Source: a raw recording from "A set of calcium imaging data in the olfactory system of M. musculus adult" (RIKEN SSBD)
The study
In vivo two-photon GCaMP imaging in adult mice of sensory neurons, their axon terminals in olfactory bulb glomeruli, and mitral/tufted cells. The collection compares activity during nasal airflow (natural breathing, artificial sniffing or continuous flow) and during odors at several dilutions.

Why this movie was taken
It is one recording of many, the continuous-airflow condition for benzaldehyde 1:10000; a periodic-airflow recording (one artificial sniff per 0.6 s) is also in the set. Odor, dilution, airflow and cell type (mitral/tufted, probably dendrites in glomeruli) are inferred, mostly from file labels; the odor itself may be pulsed. Both panels show the same 509 x 24 µm strip. Top: GCaMP fluorescence (gray, brighter with higher calcium). Bottom: dF/F against the mean of 41-46 s: black no change, red +30%, yellow +80%, white +150% or more, blue -25%, cyan -50%; blurred by 4 µm. There are 188 frames, 0.106 s apart, each the mean of 3 scans, covering 41.0 to 60.8 s of a 315 s recording. Stimulus times are not recorded; the first of six presentations is inferred at about 48 s from sampled trials of the series. No motion or bleaching correction.

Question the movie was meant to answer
Does calcium signal in this strip change around the odor presentation under continuous airflow, and if so where, when and in which direction?

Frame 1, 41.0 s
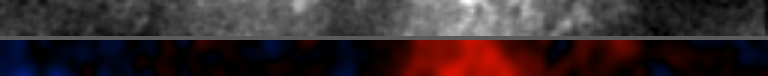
In the olfactory bulb, sensory neurons that express the same odorant receptor send their axons to shared glomeruli. There they release glutamate onto the dendritic tufts of mitral and tufted cells, while periglomerular and short-axon interneurons shape the exchange. This strip probably crosses several such tufts, each a neuropil ball with a median effective diameter of about 78 µm in young adult mice (PMC12686850). GCaMP reports calcium entering the dendrites during spiking and synaptic drive; GCaMP6f, for example, decays in about 150 ms (PMC7378796), though the variant here is unknown. Sniffing normally packages this input into pulses, partly because airflow itself drives mitral/tufted cells (PMC3027679). Here steady flow removes that rhythm, so the experiment asks what dilute benzaldehyde does to tuft activity without sniff timing.

The odor is not expected until about 48 s, yet one domain roughly 70 µm wide is already active, about 20% above its own 41-46 s mean at its core. Its size and coherence suggest the tufts of one glomerulus firing together, probably in a spontaneous burst; tufted cells in slices burst spontaneously and mitral cells show spontaneous long depolarizations (PMC5776129). A residual airflow pulse is less likely: in the companion recording with pulsed airflow all territories rise together, whereas here only adjoining neuropil is raised, by about 5%. Because the reference window includes this moment, the domain must fall below that mean at other times before 46 s.

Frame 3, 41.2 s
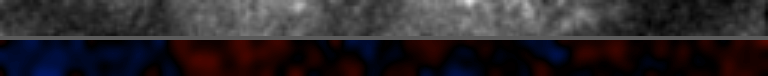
The active glomerulus has ended its burst: calcium at its core falls from about 20% above its mean to roughly that mean within 0.2 s, with about half the drop in the first 0.1 s. The tuft texture stays in place as it dims, so this is calcium loss rather than tissue movement. Mitral/tufted spiking has probably stopped or slowed sharply, letting pumps and exchangers clear dendritic calcium. Periglomerular GABA release could have helped, since reciprocal inhibition between tufted and periglomerular cells is strong in bulb slices (PMC8664379), but it is not visible here. The fall is about as quick as a fast GCaMP allows, and the signal may not yet have reached its floor.

A second domain, about 80 µm wide and separated from the first by dimmer neuropil, brightens by about 5%. That is small, but quiet neuropil elsewhere in the strip varies by only about 1%, so it is probably neural and suggests that the second glomerulus has its own timing. None of this can yet be attributed to odor.

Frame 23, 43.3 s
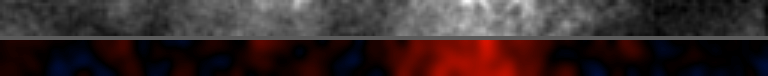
The middle glomerulus fires a new burst. Its calcium climbs from slightly below its mean at 43.0 s to about 16% above it at 43.3 s, about 20% at the core, across roughly 75 µm with weaker flanks. This is the glomerulus that was active at 41.0 s. Its calcium reached a floor about 10% below the mean by 41.4 s, rebounded weakly at 41.7 s and dipped again at 42.0 and 42.9 s, so it is restless between bursts. Repeated bursting under steady flow, well before the expected odor, fits intrinsic and dendrodendritic excitation recruiting sister mitral/tufted cells.

The second glomerulus rises and falls as a unit by about 5-8%, peaking at 41.3, 42.3 and 43.2 s. The last two coincide with rises in the middle glomerulus, one of them the onset of its burst, but the first comes while the middle is falling. Some drive may therefore be shared at times, though the territories beyond these two do not join, unlike the strip-wide pulses that airflow produces in the companion recording. Neuropil at the extreme far end, perhaps another glomerulus, rises by 8-9% at about 41.9 and 42.9 s, in step with neither. Any odor response must stand out against these local fluctuations.

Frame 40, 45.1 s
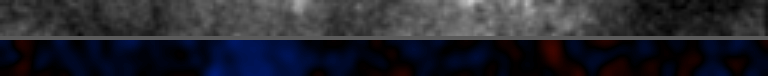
The middle glomerulus ends its second burst much as it ended the first. Its calcium drops from about 16% above the mean to the mean within 0.2 s, then reaches roughly 8% below it at 43.9-44.1 s. Mitral/tufted firing has probably paused while pumps and exchangers clear dendritic calcium. The reference mean includes both bursts, so this dip may simply be the quiet floor and need not mean active inhibition, although GABA from periglomerular cells could help hold it there. A weak rise of about 7% at 44.6 s fades without growing into a burst.

The second glomerulus, still intact as a unit, rises about 5% for one moment at 44.8 s, when its neighbour is at its mean, then falls to about 5% below by 45.1 s. The extreme far end rises about 8% at 44.7-44.8 s. These small swings differ from territory to territory, which favours independent local drive over one shared airflow signal. This is still pre-odor variability: bursts last well under a second and recur irregularly.

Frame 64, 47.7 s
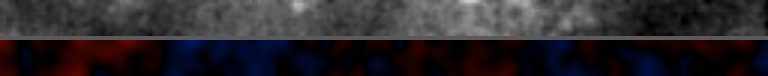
The glomeruli keep fluctuating at a low level, and no burst on the scale of the earlier two occurs. The middle glomerulus instead produces two small events about 0.6 s apart, each about 7% above its mean, at 46.1-46.2 s and 46.7-46.8 s, separated by a dip to about 10% below at 46.5 s. Groups of its mitral/tufted cells probably fire together briefly without recruiting the rest.

The second glomerulus moves differently. It is slightly raised at 45.6 s, about 5% low at 45.9 and 46.2 s, about 5% high at 46.4 and 46.9 s, and low again from 47.2 s. It therefore sometimes opposes the middle glomerulus, as at 46.2 and 46.4 s, and sometimes joins it, as at 46.9 and 47.2 s. So far the two signals are essentially uncorrelated, which is what separate synaptic input and intrinsic excitability would give; neither steady lateral inhibition nor one shared airflow drive is needed.

Neuropil beyond the second glomerulus rises about 4% at 46.8 s, dips, and rises about 6% at 47.6 s. These reversals are still background, with no sustained odor response.

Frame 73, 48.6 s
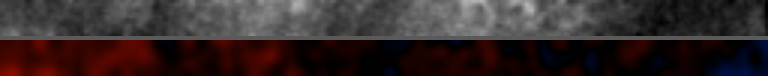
A territory beyond the second glomerulus is the first to brighten as the expected odor time passes. After a shared dip of about 7-8% in the two glomeruli at 48.1-48.2 s and a recovery to their means by 48.3-48.4 s, calcium in this end domain jumps within 0.1 s from its mean to about 9% above it, evenly across about 100 µm. That is larger than any earlier swing there, and its coherence suggests another glomerulus. At the same moment the second glomerulus is about 5% up and the middle one only about 3%.

This could be the first benzaldehyde-driven glutamate release onto mitral/tufted tufts, beginning where receptor input is strongest or fastest. Rebound from the shared dip would fit the two glomeruli, but not the end domain, which had not dipped. An airflow change as the odor valve opens is possible too. The opposite end of the strip does not brighten, which argues against a uniform change in focus. The rise is still smaller than the spontaneous bursts of the middle glomerulus, so whether it persists is the test.

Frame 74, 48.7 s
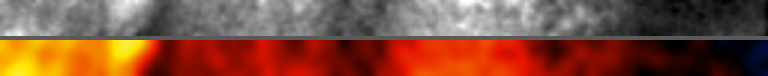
Mitral/tufted tufts in several glomerular territories now fire together, probably as benzaldehyde-driven glutamate release recruits them. Within 0.1 s, the end domain climbs from about 9% to 50-70% above its mean, roughly four times the mean peak of the earlier bursts. Its steep edge against the second glomerulus supports the guess that it is a separate glomerulus, about 100 µm of which lies in the strip. The middle glomerulus rises from about 3% to 36%, while the second reaches only about 20%.

The small rise at 48.6 s is the start of this event, and the end domain leads: it was first to move and is now furthest up its rise. Such staggered and unequal recruitment fits receptors that differ in sensitivity to one odor, with dendrodendritic excitation probably steepening the rise. The far end stays near its mean, and sharp domain borders make focus drift unlikely. A simple airflow transient at valve opening is a poorer explanation: in the companion recording, airflow pulses swing the middle glomerulus by 10-20% but the end domain by only a few percent, the reverse of the order here. Detector offset dilutes these percentages, most in dim tissue, so they are lower bounds.

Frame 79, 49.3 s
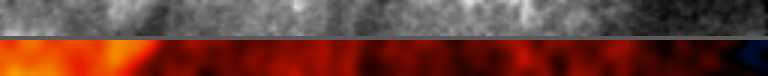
The odor-timed event peaks, then recedes at different speeds in different glomeruli. By 48.9 s tuft calcium reaches on average about 88% above its mean in the middle glomerulus, 85% in the end domain and 45% in the second glomerulus. The end domain gets there about 0.1 s before the middle one, which is still climbing. The middle glomerulus then falls to about 59% at 49.0 s and 12% by 49.3 s, while the second falls to about 14%. The end domain drops to 45% by 49.2 s and then stops falling.

The middle glomerulus loses a larger share of its calcium over the first 0.2 s, so its mitral/tufted firing probably stops more abruptly, through inhibition within the glomerulus or briefer receptor input. The plateau in the end domain cannot be slow clearance alone, because its calcium was falling fast just before; renewed firing there is probably already replacing what is lost. Steady airflow thus has not produced a steady response, although the odor pulse length is unknown.

The far end, nearly still at first, rises by 10-14% and falls back, so weak recruitment or out-of-focus neuropil signal extends there too.

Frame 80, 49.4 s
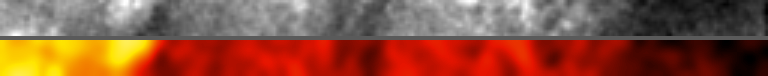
The tufts fire again before the first event has fully decayed, so the odor-timed response is repeated bursts rather than one transient. Within about 0.1 s, calcium in the end domain climbs from 45% to about 71% above its mean. The middle glomerulus rises from 12% to about 27% and the second from 14% to about 24%. The end domain again leads, being most of the way to a new maximum while the middle glomerulus has barely begun. The fall in the middle glomerulus was therefore a pause, not the end of its response.

The restart in all three within about 0.1 s suggests a shared drive, probably a new volley of receptor input that reaches or excites the end domain first, with dendrodendritic excitation adding to it in each tuft. It comes about 0.64 s after the first steep rise. A leftover sniff rhythm is unlikely to set that interval, since before the odor these territories show no 0.6 s swing like the one imposed in the companion recording. A pulsed odor, breathing, or a circuit recovering from inhibition could. The end domain keeps its sharp border, and the far end rises only a few percent, which argues against movement.

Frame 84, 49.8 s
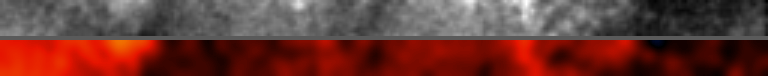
The second odor-timed burst peaks and ends in all three glomeruli, repeating the first at lower strength. The end domain peaks first, near 78% at 49.5 s. The middle glomerulus jumps from 27% to 58% at 49.5 s and peaks at 63% at 49.6 s, and the second reaches about 28%. By 49.8 s the middle, end and second have fallen to about 16%, 31% and 9%.

The end domain again leads and keeps the most calcium, so this sequence is reproducible and probably reflects earlier and longer receptor input there, or weaker inhibition. The second glomerulus now clears in about the same proportion as the middle one. Smaller peaks in the middle and second glomeruli could reflect receptor adaptation, reduced glutamate release or growing GABAergic inhibition; repeated inhalations more often weaken than strengthen glutamate release onto these dendrites (PMC8059884). The calcium peaks come about 0.6 s apart. That is close to the artificial sniff period, but no such rhythm is detectable before the odor, so pulsed odor, breathing or circuit timing is likelier than leftover airflow. The far end rises again by 12-15%, as much as in the first burst, then falls to about 7%.

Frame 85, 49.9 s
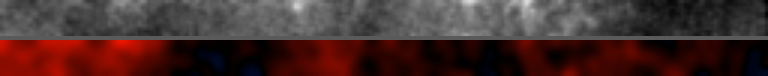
The second burst keeps clearing, as calcium entry falls and tuft dendrites pump out what remains; no third burst has begun. In 0.1 s the end domain drops from 31% to about 18% above its mean and the middle glomerulus from 16% to about 3%. The second glomerulus settles at its mean over most of its width.

A band about 55 µm wide still holds 10-14%. It covers the second glomerulus's edge and the dimmer neuropil between it and the middle one, rather than part of the middle tuft. Periglomerular cells or other processes around the glomeruli may stay active longer there, or out-of-focus dendrites may contribute. The bright processes on the middle glomerulus's other side lose calcium about as steeply as the glomerulus itself, so they probably share its drive.

The end domain again stays active longest, fitting more sustained receptor input or weaker inhibition there. If the 0.6 s spacing repeats, another burst should peak near 50.1-50.2 s.

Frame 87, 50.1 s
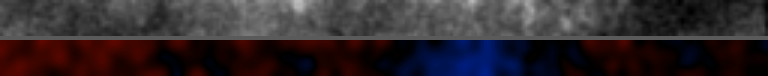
The tufts return toward rest, each toward its own level, and no third burst has started. The middle glomerulus drops from about 3% above its mean to 5-6% below it, about 10% below at its core, by 50.0-50.1 s. That matches the floor it reached after its spontaneous bursts, so paused mitral/tufted firing and calcium clearance suffice to explain it; GABAergic inhibition may contribute, but suppression below rest is not shown.

The band between the middle and second glomeruli falls from about 10% to 3% as the middle core sinks below its mean, so it clears later than the tufts on either side and is not simply part of the middle one. The end domain keeps declining, from 18% to about 7% above its mean, again the slowest to clear. The second glomerulus is at its mean at 50.0 s and about 3% above at 50.1 s, within background variation.

A burst peaking at 50.1 s is now ruled out, and none is visibly rising toward 50.2 s, so the two bursts do not begin a continuing 0.6 s rhythm; a delayed burst remains possible.

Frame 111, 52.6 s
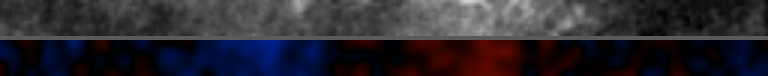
The odor-timed response has ended, and the middle glomerulus goes below its usual level before it fluctuates again. Its tufts stay about 5-9% below their mean without a break from 50.0 to 50.8 s, about 10% below at the core. Its earlier dips were similarly deep but lasted only about 0.3 s. Most other tissue stays near its mean through this time, so bleaching or focus change is unlikely. Mitral/tufted firing there is probably held down by inhibition recruited by the response, or by a fall in tonic glutamate input; in other bulbs suppressed mitral/tufted calcium usually goes with reduced glutamate input (PMC8059884). In the companion recording the same glomerulus also runs low after its response.

The end domain returns to about its mean by 50.3 s, so elevated calcium lasted only about 1.6 s, and then varies by about 5%. The middle glomerulus recovers briefly to about 7% above its mean at 51.3 s, sinks again to 6-9% below by 51.6-52.0 s and rises to about 8% at 52.5 s, as the second falls to about 7% below. The extreme far end brightens by about 9% at 51.6-51.8 s on its own. These are the small local events seen before the odor.

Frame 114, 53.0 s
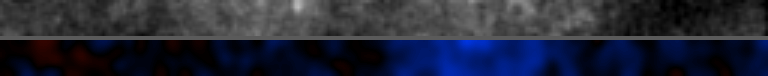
The middle glomerulus's tufts lose calcium together, so the rise at 52.5-52.6 s was only a small event rather than the start of a burst. They fall from about 6% above the mean to about 4% below by 52.8 s. The loss then slows, leaving roughly 12% below across about 100 µm by 53.0 s. Mitral/tufted firing has probably paused while pumps and exchangers clear the dendrites.

This dip is slightly deeper than the floor of about 8-10% seen earlier, so it may include added GABAergic inhibition or loss of tonic drive. Neuropil toward the far end also dims by about 3%, so bleaching or focus drift could add a few percent.

The second glomerulus recovers from its dip to about its mean at 52.9 s, then slips slightly. The two move in opposite directions here, but their signals were uncorrelated before the odor, so one such swing is what independent fluctuation would produce and need not mean lateral inhibition. The end domain stays at its mean, with no renewed odor response.

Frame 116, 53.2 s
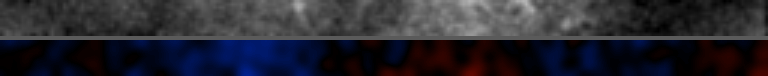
The middle glomerulus's tufts regain calcium abruptly, so mitral/tufted cells there have probably resumed firing together after their pause. They recover only partly, from 12% to about 8% below the mean, by 53.1 s, then step up to about 3% above it by 53.2 s. The last step, about 11% in 0.1 s, is as quick as a spontaneous burst onset, but it only carries the tufts back to their mean. It includes the side facing the second glomerulus, while the opposite flank stays slightly low. Such quick recovery makes bleaching an unlikely cause of the preceding dip and fits paused firing or brief inhibition.

The second glomerulus instead sinks to about 7% below its mean, another swing in the opposite direction, which partly independent drive is enough to explain. Much of the strip is slightly low at 53.1 s, so a small shared influence or focus change may also contribute. The end domain, the earliest odor responder, stays near its mean, which favours spontaneous activity over renewed benzaldehyde drive.

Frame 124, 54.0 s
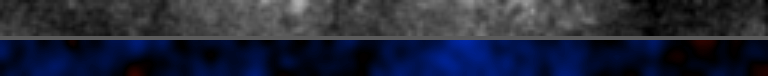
The middle glomerulus's tufts stop short of a burst. Their calcium hovers 2-3% above the mean, peaks at about 7% across the domain at 53.4 s and settles at the mean by 53.5 s, probably brief, weakly synchronised mitral/tufted firing.

The second glomerulus stays low through that event, about 9% below its mean at 53.3 s and 5-7% below until 53.5 s, then climbs to about 3% above at 53.7 s, just as the middle rises again by a similar amount. Both then fall, the middle further, to about 9% below by 54.0 s, near its usual quiet floor. The two glomeruli thus differ in one event and coincide in the next, as unrelated fluctuations would, which gives no support to lateral inhibition as a steady antagonism.

The end domain stays within about 3% of its mean until 53.9 s and takes no part. The extreme far end brightens by about 9% at 53.8-53.9 s, again on its own. Most of the strip is slightly low by 54.0 s, so focus drift or bleaching may contribute a few percent. No odor response has returned.

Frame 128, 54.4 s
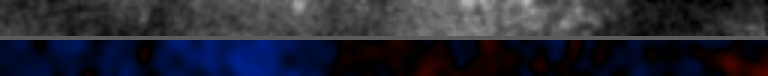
The middle glomerulus and the second glomerulus trade states again. The middle tufts regain calcium gradually, from about 9% below the mean to near it by 54.2-54.3 s and patchily just above by 54.4 s. The second glomerulus sinks from about 4% to 9% below its mean, with a partial recovery at 54.2 s. Such a graded, uneven return probably reflects scattered mitral/tufted firing resuming, rather than the synchronous recruitment behind a burst.

The dimmer neuropil between them stays within about 2% of its mean throughout. It fluctuates little outside the odor response, as expected of tissue between glomeruli with few tuft dendrites, and its steadiness makes bleaching or focus drift a poor explanation for the swings on either side. The opposite movements of the two glomeruli follow joint ones at 53.7-54.0 s, so independent input is enough to explain them.

The end domain nears its mean at 54.2 s, then slips about 4% low, so this odor responder remains quiet. A weak rise at the far end lies in dim neuropil and may be noise.

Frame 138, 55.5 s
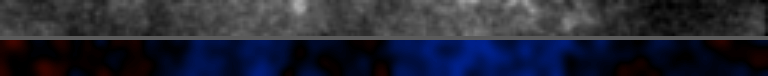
The middle glomerulus produces one brief, weak calcium event, probably a few mitral/tufted cells firing together without recruiting the rest into a burst. Its tufts drift about 5% low by 54.8 s, rise to about 4-5% above the mean at 55.2 s for a single moment, then fall to about 3% below by 55.3 s and 9% below by 55.5 s. That drop returns them to their usual quiet floor, so a firing pause and calcium clearance are enough to explain it. Neither neighbour rises at 55.2 s, which favours local drive over a shared airflow pulse or focus change.

The second glomerulus stays about 4-6% low throughout, now often alongside the middle one, so the two do not always oppose each other. The neuropil between them again stays near its mean while both flanks dim, so the dimming belongs to the tufts and is not a uniform loss of signal. The end domain recovers from about 5% below to 1-2% above its mean by 55.4-55.5 s, with no renewed odor-sized response.

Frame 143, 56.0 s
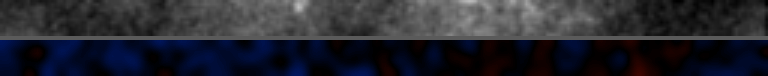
The middle glomerulus produces another weak calcium event, probably a subset of mitral/tufted cells firing together without recruiting a burst. Its tufts recover from about 9% below the mean at 55.5 s to 3-4% below by 55.6-55.7 s. They then step up to about 5% above at 55.8 s. The rise shrinks to patches by 55.9 s and is at the mean by 56.0 s, short of the usual quiet floor. It follows the 55.2 s event by about 0.6 s, but at this size one interval could be chance.

The second glomerulus climbs to its mean by 55.7 s, before the middle one rises, then slips 4-5% low. The neuropil between them changes by no more than about 2%, as it has throughout this quiet period. The end domain is about 5% below its mean during the middle event, which argues against shared brightening or renewed odor drive.

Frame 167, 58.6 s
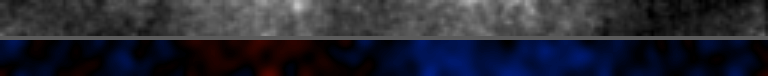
The second glomerulus now produces the clearer events, while the middle glomerulus mostly stays near its quiet floor. Calcium in the second rises to about 3-4% above its mean across most of its width at 56.1-56.2 s, sinks to about 8% below by 57.1 s, climbs to about 4-5% above across roughly 90 µm at 57.6-57.7 s, is about 7% low at 58.2-58.3 s and just above its mean again by 58.6 s. Mitral/tufted cells there probably fire in loosely synchronised spells; none approaches a burst.

The middle tufts drop to about 9% below their mean at 56.4 s, just after the second's first rise, and reach their mean only around 57.1-57.4 s. From 57.6 s they stay about 4-8% low for a second, whether the second glomerulus is up or down. This mix fits separate drive to each glomerulus rather than fixed antagonism. Most of the strip drifts slightly low by 58.2 s, so bleaching or focus may contribute one or two percent, less than the middle glomerulus has lost. The end domain stays within about 5% of its mean, showing no renewed benzaldehyde response.

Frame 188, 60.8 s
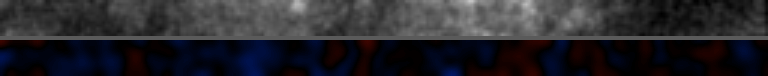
The end domain, the first responder at the expected odor time, produces a small event of its own. After most of the strip sinks to about 2-6% low by 59.3 s, its tufts rise together to about 5% above their mean at 60.1 s and fade within 0.1 s. The rise spans roughly 100 µm and stops sharply at the second glomerulus, which is about 5% low. The extreme far end then brightens by 6-8% at 60.2-60.3 s, while the middle glomerulus is at its floor, about 9% low; the middle recovers to about 4% above at 60.6 s, and by 60.8 s all are near their means. These are probably brief, local spontaneous firing.

Over the movie, the clear increase is the 48.6-50.1 s double burst, strongest in the end and middle domains and far above background. It probably reflects benzaldehyde rather than airflow, because the end domain scarcely follows airflow pulses in the companion recording, but stimulus times are not recorded. The middle glomerulus also dips for about 0.9 s after the response, longer than any dip before it. Later its level drifts a few percent low, which bleaching or focus explains only in part. Outside the response, the middle and second glomeruli are uncorrelated.

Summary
In the olfactory bulb, sensory neurons carrying the same receptor converge on glomeruli, where glutamate drives mitral/tufted tufts while local interneurons restrain them. GCaMP in this strip, probably from those tufts, shows at least three domains. Before the expected odor, the middle glomerulus bursts to about 16-17% above its mean (about 20% at its core) at 41.0 and 43.3 s and drops to a quiet floor about 8-10% below; the second glomerulus fluctuates by about 5-8%. Outside the response the two are uncorrelated, so their local events need neither shared airflow nor steady lateral inhibition. Around the expected odor time, calcium rises from 48.6 s, first in the end domain, and peaks at 48.8-48.9 s, at about 85% in the end domain, 88% in the middle and 45% in the second. A weaker second burst peaks near 49.5-49.6 s (78%, 63% and 28%). The end domain clears slowest, and the middle then stays below its mean until about 50.8 s. Benzaldehyde-driven glutamate release, amplified dendrodendritically and cut short by adaptation or GABAergic inhibition, would explain the bursts but is not shown. Thereafter only small, local fluctuations appear.

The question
The movie answers this partly. Calcium clearly changes near the inferred odor time: it increases from 48.6 s, steeply at 48.7 s, in two bursts, and is largely gone by 50.1-50.3 s. The increase is strongest in the end and middle domains, about half as large in the second glomerulus and 10-15% at the far end; detector offset makes all these percentages lower bounds, most so in dim tissue. The only decrease tied to the response is in the middle glomerulus, 5-9% below its mean without a break from 50.0 to 50.8 s, where earlier dips lasted about 0.3 s. The response's size, breadth and sharp domain borders separate it from the spontaneous bursts and from movement. Airflow is an unlikely cause: in the companion recording, 0.6 s airflow pulses swing all territories in phase, the middle glomerulus by 10-20% but the end domain by only a few percent, yet both respond strongly at the same odor time. Attribution to benzaldehyde stays inferred: there is one presentation, no stimulus clock and no blank-odor control.

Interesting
1. The response comes as two bursts, with rises about 0.64 s apart, despite nominally steady airflow. Leftover sniff rhythm is unlikely, since the 0.6 s component in the middle glomerulus before the odor is about 2% here against about 15% with pulsed airflow. Pulsed odor, breathing or circuit recovery from inhibition remain. I am confident of two bursts but not of a continuing rhythm, since no third came at 50.1-50.2 s. Recording odor concentration, nasal pressure and breathing across all six presentations would test it.

2. The end domain leads the middle glomerulus by about 65-75 ms at half-rise in both bursts and outlasts it, although it barely follows airflow. Stronger or faster receptor input, or weaker inhibition, could do this. The order is fairly certain, as it also appears with pulsed airflow; the cause is not. Imaging axon-terminal calcium or glutamate alongside the tufts, with local GABA receptor block, could separate these.

3. The middle glomerulus stays at its floor for about 0.9 s after the response, about three times longer than any earlier dip, and also runs low after the odor in the companion recording. It could be recruited inhibition or reduced tonic glutamate release; confidence in the dip is moderate, because each recording shown here has one presentation. Averaging all six with glutamate imaging would tell.

